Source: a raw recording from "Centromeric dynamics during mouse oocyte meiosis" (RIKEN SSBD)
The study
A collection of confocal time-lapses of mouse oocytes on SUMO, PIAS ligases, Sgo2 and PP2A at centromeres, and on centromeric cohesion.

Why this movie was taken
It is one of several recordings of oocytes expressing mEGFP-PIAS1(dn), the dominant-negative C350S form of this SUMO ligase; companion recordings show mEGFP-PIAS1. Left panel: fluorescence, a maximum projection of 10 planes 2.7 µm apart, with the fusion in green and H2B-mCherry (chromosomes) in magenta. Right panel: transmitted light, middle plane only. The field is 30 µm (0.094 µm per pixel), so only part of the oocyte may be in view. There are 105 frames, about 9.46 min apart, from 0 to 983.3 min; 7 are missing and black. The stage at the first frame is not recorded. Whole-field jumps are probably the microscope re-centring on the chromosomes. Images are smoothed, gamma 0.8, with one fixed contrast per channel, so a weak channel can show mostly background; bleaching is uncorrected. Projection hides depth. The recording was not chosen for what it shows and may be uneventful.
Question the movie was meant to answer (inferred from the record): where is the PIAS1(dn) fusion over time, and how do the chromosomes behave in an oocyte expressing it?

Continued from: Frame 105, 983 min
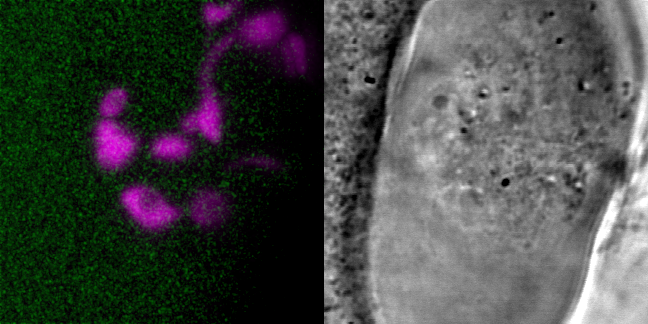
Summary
Prophase arrest in a mouse oocyte keeps bivalents inside the germinal vesicle. When it lifts, Cdk1 activity normally dissolves the envelope, a spindle aligns the bivalents, and separase cuts arm cohesin so that homologues part. In this movie PIAS1(dn) filled the intact nucleus, began leaking by 38 min and had spread through the cytoplasm as a faint haze by 47 min, when germinal vesicle breakdown was complete. Chromosomes condensed into about 20 bivalents, which spread until about 132 min and then swung and changed places until about 208 min, while their group became oblong. From 217 min they elongated along a shared axis and converged, implying that the unlabelled spindle was becoming bipolar. They neared an equator at 331 min, loosened by 397 min and regrouped by 444 min. Homologues separated between 444 and 463 min, about 7 h after breakdown. Chromosomes stayed condensed, formed no nucleus, and spread again from 529 min in a probable prometaphase II that was last seen at 577 min. From about 600 min the field probably followed the first polar body, whose chromatin scattered, stretched into threads and clumped until 983 min. The rest of the oocyte's meiosis II was not followed.

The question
The movie answers partly. Before breakdown PIAS1(dn) is diffuse in the nucleoplasm and weaker over the nucleolus. From 47 min it is a faint, even haze, no brighter on chromosomes than beside them and without detectable foci; dilution can explain the drop, but weak binding or degradation cannot be excluded. Later the haze over the oocyte brightens, from more fusion or shallower imaging. The comparison with companions is informative: in two oocytes expressing PIAS1 the fusion forms clear chromosomal foci, in one about an hour after anaphase I and in the other late in an undivided meiosis I. Neither this oocyte up to 577 min nor three companions expressing PIAS1(dn) show such clear foci. The C350S form may therefore fail to concentrate there, although expression level and contrast differ between recordings.

In this oocyte bivalents condense (47–104 min), come under tension (217–293 min), align unsteadily (331–444 min) and separate homologues (454–463 min). Meiotic resumption and anaphase I are therefore not blocked; the three PIAS1(dn) companions also separate homologues, between about 390 and 500 min. Equal segregation, sister cohesion and most of the oocyte's meiosis II remain unresolved, and without uninjected controls no chromosome behaviour can be assigned to PIAS1(dn).

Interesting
1. Bivalents nearly align at 331 min, scatter by 397 min, then regroup before anaphase. Kinetochore attachments may be corrected repeatedly. The sequence is fairly certain, the cause is not. Labelled kinetochores and tubulin, compared between PIAS1(dn), wild-type PIAS1 and uninjected oocytes, would test it.

2. Chromatin in the probable polar body forms threads: one detaches by 652–662 min and is later crossed by another chromosome, and a second fades by 945 min. This could reflect entangled DNA, residual microtubule pulling or degeneration. The threads are clear; real breakage is only moderately likely, since projection can mimic it. Finer z-sections, DNA-damage and death markers, and nocodazole added after extrusion would separate these options.

3. The probable polar body looks large: about 22 µm wide and at least 30 µm long at 983 min, with organelles gathered around its chromosomes beside a smooth zone. It also changes shape, with a lobe bulging at 804–823 min and a passing cleft at 908–927 min. The spindle may have migrated incompletely before division, or the cell may simply be flattened. Confidence is low from one plane. Whole-oocyte volume imaging with tubulin and actin labels, against controls, would decide.

